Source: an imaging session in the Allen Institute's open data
# One blink, two visual areas: V1's input layer loses its picture code and LM keeps most of its own

For 37 minutes, the excitatory neurons in this mouse's visual cortex reported almost without error which of eight photographs was on the screen. Then the mouse blinked. From one flash to the next the familiar patterns of activity vanished, and they only partly returned. The cells were as active as before, but many stopped answering their pictures and some others began. The likeliest cause is something that the eyelid spread over the eye.

The accident suggests that the stages of vision depend unequally on their input. Reliable cells at the depth of the input layer of primary visual cortex (V1) kept about a tenth of their response. Those in the next area, the lateromedial area (LM), kept about three fifths at the same depth and four fifths overall. The same hour also holds the mouse's first encounter with a missing stimulus, and a deep lull in the cortex when it drank.

## The circuit and the task

Signals from the eye pass through the thalamus and enter V1 mainly in layer 4. Layers 2 and 3 pass them on to other cortical areas, LM prominent among them, and layer 5 sends output to the rest of the brain.

Here 977 excitatory neurons carrying the calcium indicator GCaMP6f were imaged together, about 11 times a second, at four depths in each area: roughly 70, 175, 280 and 370 µm. Going by depth alone, the first lies at the border of layers 1 and 2, the second in layers 2 and 3, the third near layer 4 and the last in upper layer 5. A "calcium event" below is a sharp rise in fluorescence, probably a burst of spikes.

The mouse, a 106-day-old male, was head-fixed on a running disc. A photograph flashed for a quarter of a second every three quarters of a second, repeating until another replaced it. Licking at the change earned water. The mouse knew the pictures from 11 earlier sessions, but this was the first day on which an occasional flash was left out. Grey screen came before and after the hour-long task, and a short film ended the session. Before the blink the mouse ran almost constantly and caught 81% of changes, typically in 0.38 s. Numbers refer to that period unless they concern the blink or the film.

## A few cells, mostly deep, are enough to name the picture

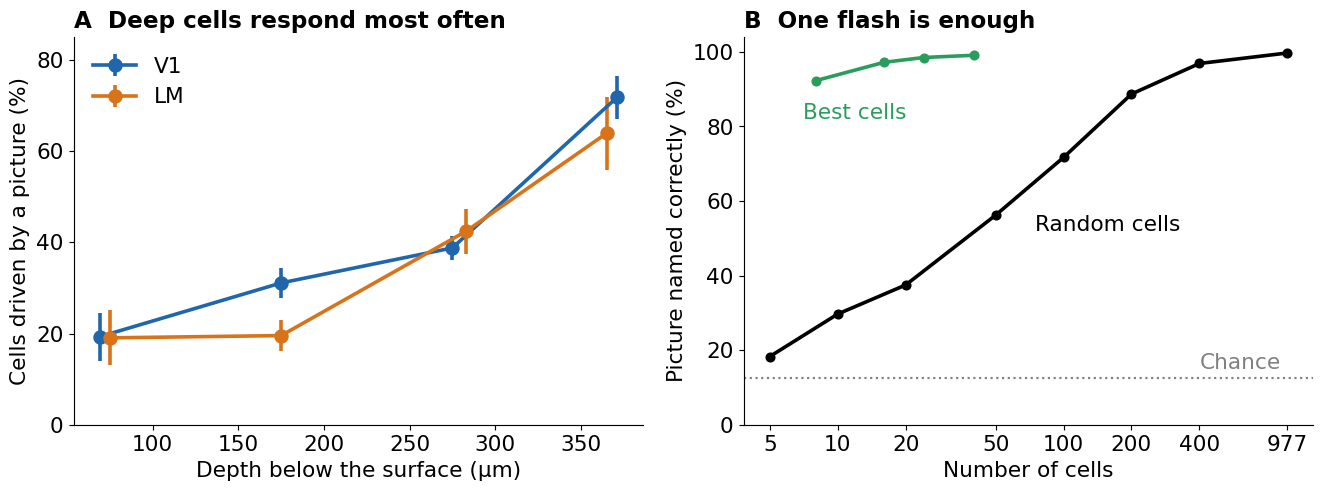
At least one picture drove a consistent rise in 37% of cells, and about half of these answered only one picture with more than half their best response. Activity was sparse. A typical flash was followed by a calcium event in 2.4% of cells, against 1.4% when the flash was left out.

Depth mattered far more than area. In V1 the driven share rose from 19% near the surface through 31% and 39% to 72% at the deepest level. In LM the shares were 19%, 20%, 42% and 64%. Faint responses are hard to tell from the glow of surrounding axons and dendrites. A stricter allowance for that glow leaves 22% of cells driven, with only the deepest level far ahead, at about half.

Outside bouts of drinking, the whole population identified the picture on 99.7% of single flashes, judged on flashes that the readout had not been trained on. Chance is 12.5%. Twenty random cells reached 38%, 100 reached 72% and 200 reached 89%. Eight well-chosen cells, one for each picture, reached 92%; five lay at the deepest level and three near the surface of V1. A downstream circuit that picks its inputs well would thus need about 25 times fewer than one wired at random.

The upper layers are generally thought to be held quiet by strong inhibition, which would explain the gradient, and long familiarity may quieten them further. Some of the gradient could be selection, since weakly active cells are harder to find at depth.

## A blink changed which cells answered

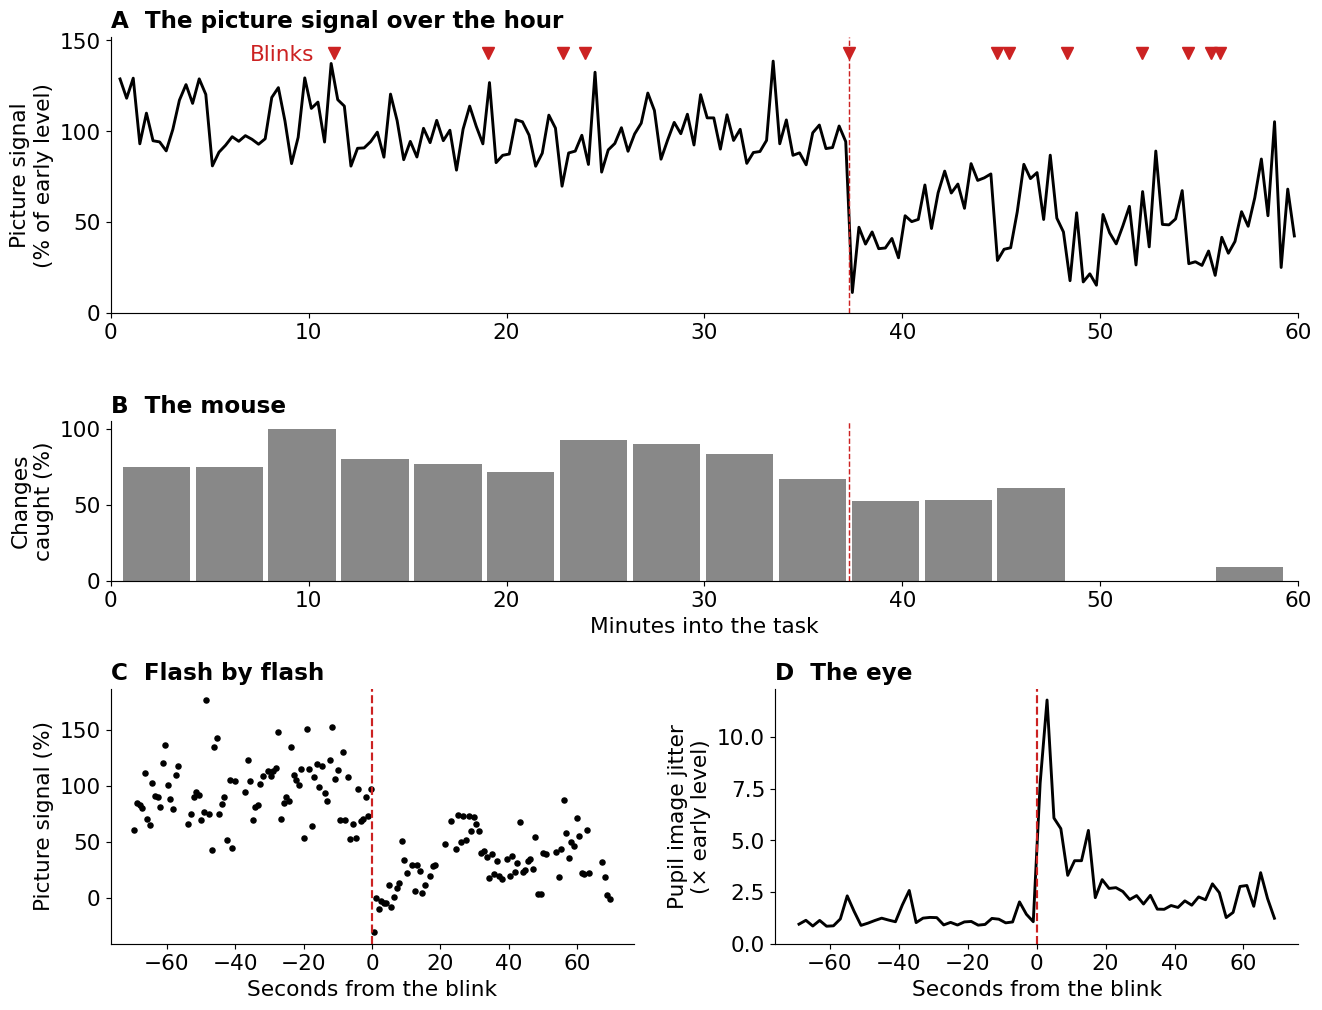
The "picture signal" in the figure is the strength with which a flash evokes that picture's usual pattern across the population. At 37.2 minutes the eye closed for about half a second, and six seconds later it blinked again for 0.2 s. At this second blink the signal dropped to about zero and stayed there for some seven seconds. It averaged 33% of its early level over the first minute and crept back to about 70% over seven minutes. Further blinks knocked it from 72% to 31% at 44.8 minutes, and briefly below 20% at 48.3 minutes. From then on the mouse sat still about half the time, and the signal followed its running, averaging 69% when it ran and 26% when it sat.

The cortex had not gone quiet. Cells produced 4.1 events per minute in the five minutes before the blink and 4.0 in the five after. Of 129 cells that had reliably answered a favourite picture, 58% lost more than half of that response over the next 11 minutes. In the 11 minutes before the blink, only 8% had done so. Meanwhile 41 cells began answering a picture they had ignored, against five in the earlier stretch. Picture identification fell to 84%. A readout trained afresh did no better (85%), so information had been lost as well as rearranged.

The brain does not seem to have slipped under the microscope. All eight fields moved sideways by less than 1 µm, and the cells' resting brightness changed by only about 1%, much as it did at other times. Cells that lost their picture response still produced calcium peaks 94% as large as before. Running and arousal do not explain it either. Among flashes with similar speed, pupil size and gaze, the signal was 102% before and 54% after, though the eye was harder to track afterwards.

The eye itself offers a clue. At the same blink, the tracked position of the pupil began to jitter from one video frame to the next. The jitter rose sixfold in the first ten seconds and then stayed about twice its earlier size during running. My guess is that the lid dragged fluid or debris across the cornea, distorting both the camera's view in and the mouse's view out. That would fit a sudden onset, slow clearing and renewal by later blinks. The evidence is indirect, however. Four earlier bouts of blinking did no lasting harm, not every later blink lowered the signal, and the amount of jitter did not track the signal's later ups and downs.

The mouse caught 55% of changes in the 11 minutes after the blink, down from 81%. After the blink at 48.3 minutes it all but gave up, catching 2 of 63. Poor vision need not be the whole reason. In those first 11 minutes its licks to unchanged pictures also fell, from 14% to 6%, and the cells still identified 96% of the new pictures at changes. Discomfort or fading thirst could have contributed.

Other work has shown that changes in behavioural state can pass for drift in the cortical code (Sadeh and Clopath, 2022, eLife). This session suggests that the condition of the eye can do so too. A comparison of the first and second halves of the hour would have looked like plasticity.

## V1's input layer lost the most and LM the least

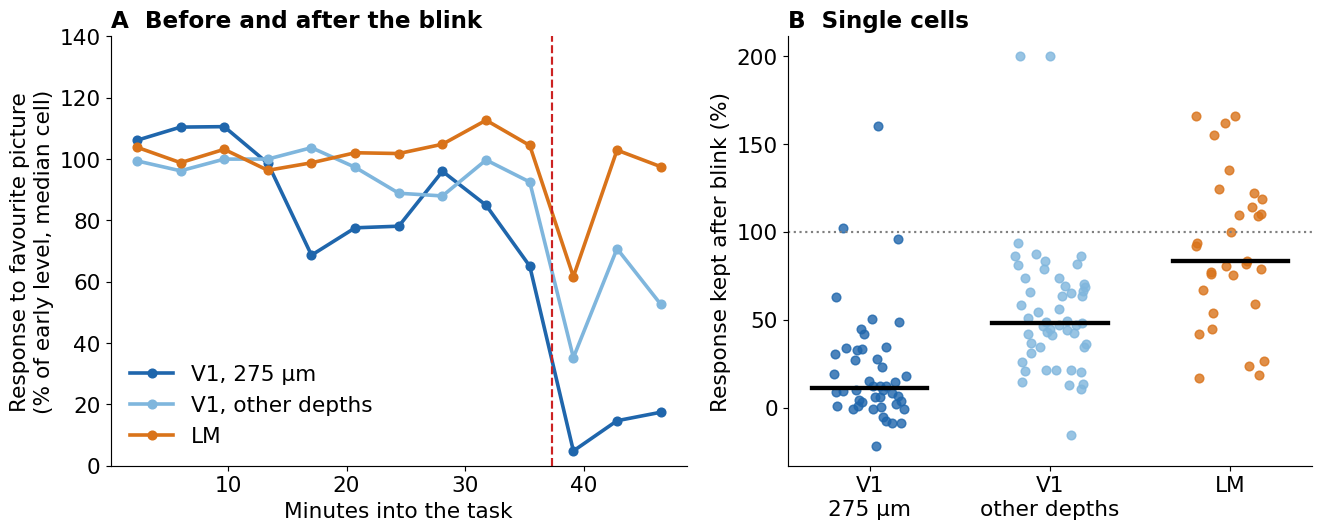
Over the 11 minutes after the blink, the median reliable cell at 275 µm in V1 kept 11% of its response to its favourite picture (46 cells). At other V1 depths the median was 48% (52 cells, two of them drawn at the figure's 200% ceiling). In LM it was 84% (31 cells). In the 11 minutes before the blink, the same groups stood at 86%, 96% and 104%, and the first was already sagging in the last few minutes. LM did dip, to about 60%, but it was back at its old level within several minutes, while V1's input layer stayed down.

LM was not equally sturdy throughout. Its cells at the depth of the input layer kept about 60% and its deepest cells about 85%, both clearly more than their counterparts in V1. At 175 µm, where LM had few reliable cells, it showed no clear advantage.

The overall gap between the areas held when cells preferring the same picture were compared (p < 0.001), and when gaze was matched. It also showed in what the populations could convey. With a readout trained separately in each period, the cells at 275 µm in V1 fell from 85% to 46% correct, and V1 as a whole from 98% to 69%. LM, with fewer than half as many cells as V1, fell only from 92% to 81%.

The probable mechanism is pooling. A cell close to the thalamic input needs a particular pattern of light and dark in a particular place, so blur or displacement removes its drive. A cell that sums many such inputs can be driven by whichever ones remain. Receptive fields are known to grow along the mouse's visual hierarchy, from about 9° across in V1 to 12° in LM (D'Souza and colleagues, 2022, Nature Communications). One further observation here fits. Even before the blink, when gaze strayed to one side, the V1 cells at 275 µm kept only 37% of their response while LM cells kept 89%. Gaze to the other side cost much less. Cells at V1's other depths tolerated these shifts as well as LM did, so much of the pooling may already happen within V1.

LM may also draw on thalamic routes that bypass V1. And the two imaged patches may have viewed different parts of the screen, which the disturbance could have affected unequally. One accident cannot separate these possibilities.

## The previous flash sets the size of the next response

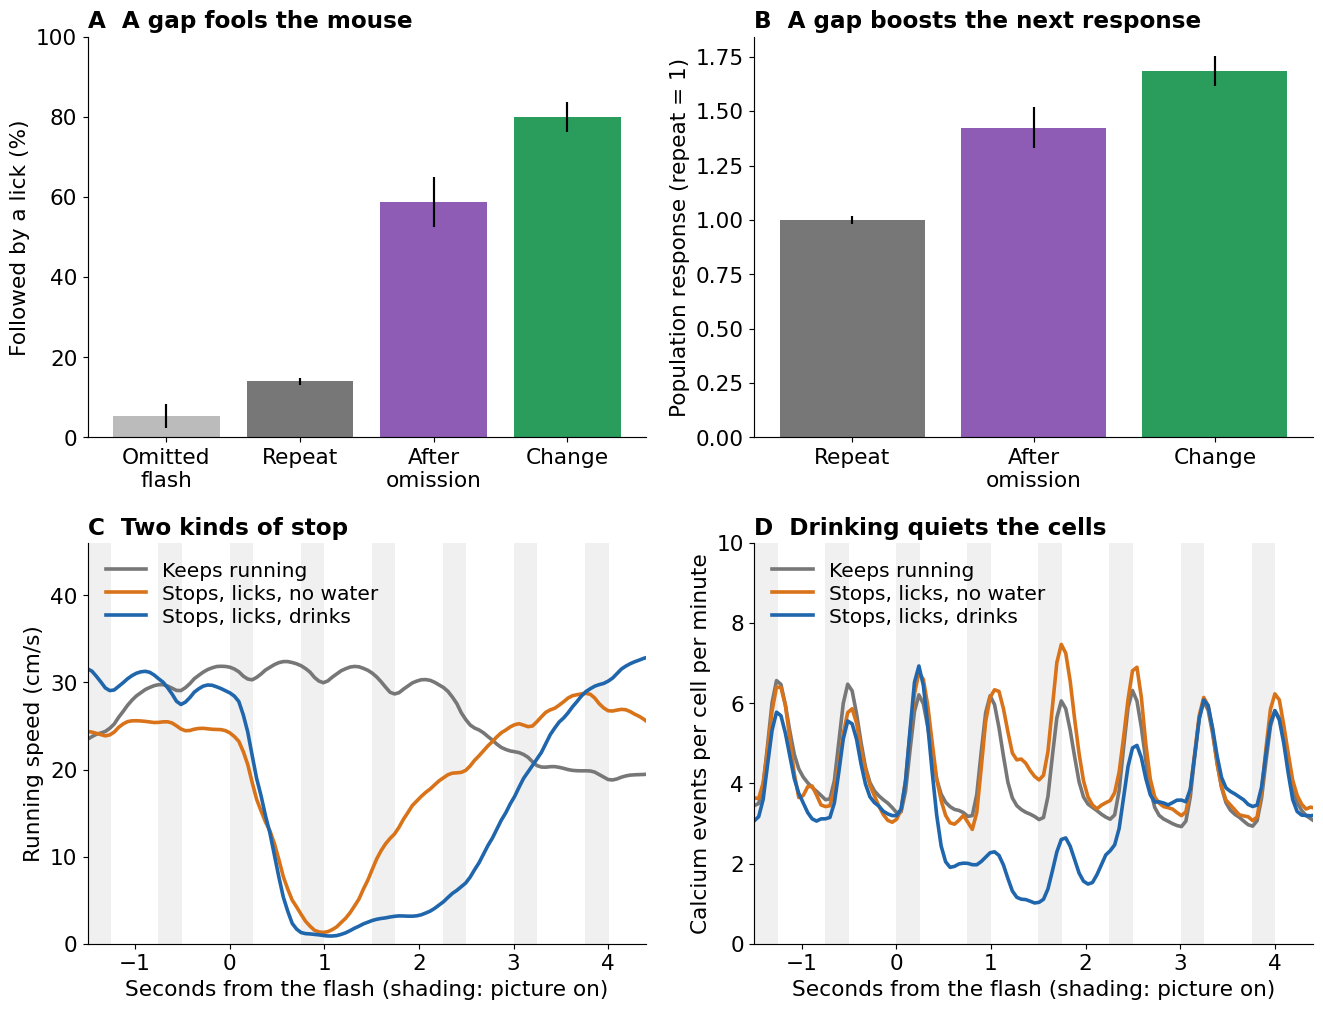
In its first 0.3 s, the population response to a picture was 1.7 times larger when it replaced another picture than when it repeated (95% interval 1.5 to 1.8). Some of this probably comes from the surrounding axons and dendrites, and in plain counts of calcium events the factor was about 1.3. The boost was similar in upper and deep layers.

Cells that dependably followed a favourite picture gave only about 1.1 times their usual response when it first appeared, and did not fade even after 25 repeats. They were singled out for answering repeats, however, and cells singled out for answering changes gave about 1.3 times on other changes. Some cells therefore say steadily what is on the screen while others favour its first appearance, but they need not form two separate classes.

That a picture was new was harder to read than which picture it was. The full population ranked a change above a repeat 91% of the time, and 100 random cells did so 74% of the time, where chance is 50%. The boost was about as large for the 22 missed changes (1.6) as for the 95 caught ones (1.7), although its pattern was somewhat less distinct. Most of the difference between a hit and a miss probably arises elsewhere.

Nor did these cells clearly announce mistaken licks. Fluorescence just after a repeat did predict them, but the mouse was already braking by then, and the resulting 2 µm shift of the brain predicted them better. Calcium events alone ranked a lick above no lick only 62% of the time.

## A picture returning after a gap was mistaken for a change

The mouse rarely licked during an omitted flash (3 of 56 occasions on which it was not already licking). When the same picture came back, it licked on 37 of 63 occasions, or 59%, against 14% for ordinary repeats. These licks came as quickly as correct ones, at 0.37 s. The time elapsed since its previous lick did not account for them.

The cortex made a similar error. The returning picture evoked 1.4 times the response to an ordinary repeat (interval 1.2 to 1.6). This is expected if the memory of the last picture is held in weakened synapses. A new picture uses rested synapses, and a longer gap rests the old ones, so both give a large response. Hu and colleagues (2021, PLoS Computational Biology) proposed this mechanism for the task and found that mice licked after about 42% of omissions.

This session catches the error at its start. The mouse fell for the first nine such gaps in a row. Across successive groups of 21 it licked 16, 12 and 9 times (p = 0.02 for the trend), while its hit rate stayed between 80% and 84%. It seems to have begun discounting gaps within about half an hour. Response size is not the whole account, though. The cortical response was not reliably larger on the occasions when the mouse was fooled. A readout that recognised 65% of real changes was deceived by only 23% of returning pictures, far less often than the mouse.

The gap itself drew little response. Only 18 cells, under 2%, climbed consistently through it, and 16 of them lay at the two deeper levels. They also began to climb before ordinary flashes, so they look like cells recovering from suppression by each picture. Electrical recordings in this task likewise found uninterrupted ramps through omissions (Nitzan and Buzsáki, 2025, Science Advances).

## Drinking quiets the cortex for two seconds

After catching a change, the mouse braked from 30 cm/s to a near standstill and drank. During the next flash and the grey interval after it, calcium events fell to 41% of their rate during running with the same picture (interval 37% to 46%). V1's input layer was again hit hardest, falling to 20%. Among 413 regularly active cells, 74% lost more than half their activity. Picture identification on that flash fell to 56%. The lull began about half a second after the change and lifted as the licking ended, some two seconds later.

Running is known to boost visual cortex, and stopping may explain part of the lull, but probably not all. On 32 occasions the mouse braked almost as fully, though more briefly, and licked about twice without getting water. Activity was then 119% of the running level. Most of these stops came with a quick eye movement, which itself was followed by a burst of activity; in the nine without one, activity was about 85%. After missed changes it was 89%, so adaptation to the new picture explains little. During drinking the eye stayed open and gaze almost always held steady.

Long spells of stillness late in the session lowered activity to 59%, and the pupil narrowed by 5% during drinking. My guess is that reward briefly puts the cortex into a resting state, perhaps by withdrawing arousal-related drive from the thalamus. Water, sustained licking and a longer stop came together, so any of them could be the trigger.

Two cells at the deepest level of LM went strongly the other way. One of them ignored the pictures but fired after 120 of the session's 133 rewards, reaching half its peak 0.6 s after the water arrived. It fired after only 5% of unrewarded licks, but also after about a fifth of missed changes, and after just one of the five free rewards that opened the task. Whether it signals reward, its expectation or the act of drinking is unknown.

## Many cells that ignore the pictures follow a film

Over the whole task, 344 cells (35%) showed neither a consistent response to any picture nor a preference among them, though together they carried a little picture information. Yet 55% of these followed the 30-second film reproducibly across its ten showings, close to the 63% found among the other cells. With the mouse running in both cases, the event rate of these film followers rose from 1.5 per minute in the task to 5.8 in the film. They were visual neurons for which eight still pictures probably held too few of the right features, or lacked motion.

That leaves 154 cells, 16%, with no detectable response to anything shown. They made up 33% and 40% of the shallowest V1 and LM cells, but only 3% and 11% of the deepest. Nearly all produced large calcium events now and then, and their median rate was 0.7 events per minute against 2.1 for the rest. Among cells active enough to be found at all, their share is an upper limit, because single spikes mostly go unseen and the film came after the trouble with the eye.

All of this comes from one mouse on one day. The sparse code, the boost at a change and the licks after omissions agree with earlier work. The sturdiness of LM rests on 31 reliable cells and an unplanned event. It makes a testable prediction: deliberately blurring or displacing these pictures should strip responses from layer 4 of V1 well before it does so in LM.

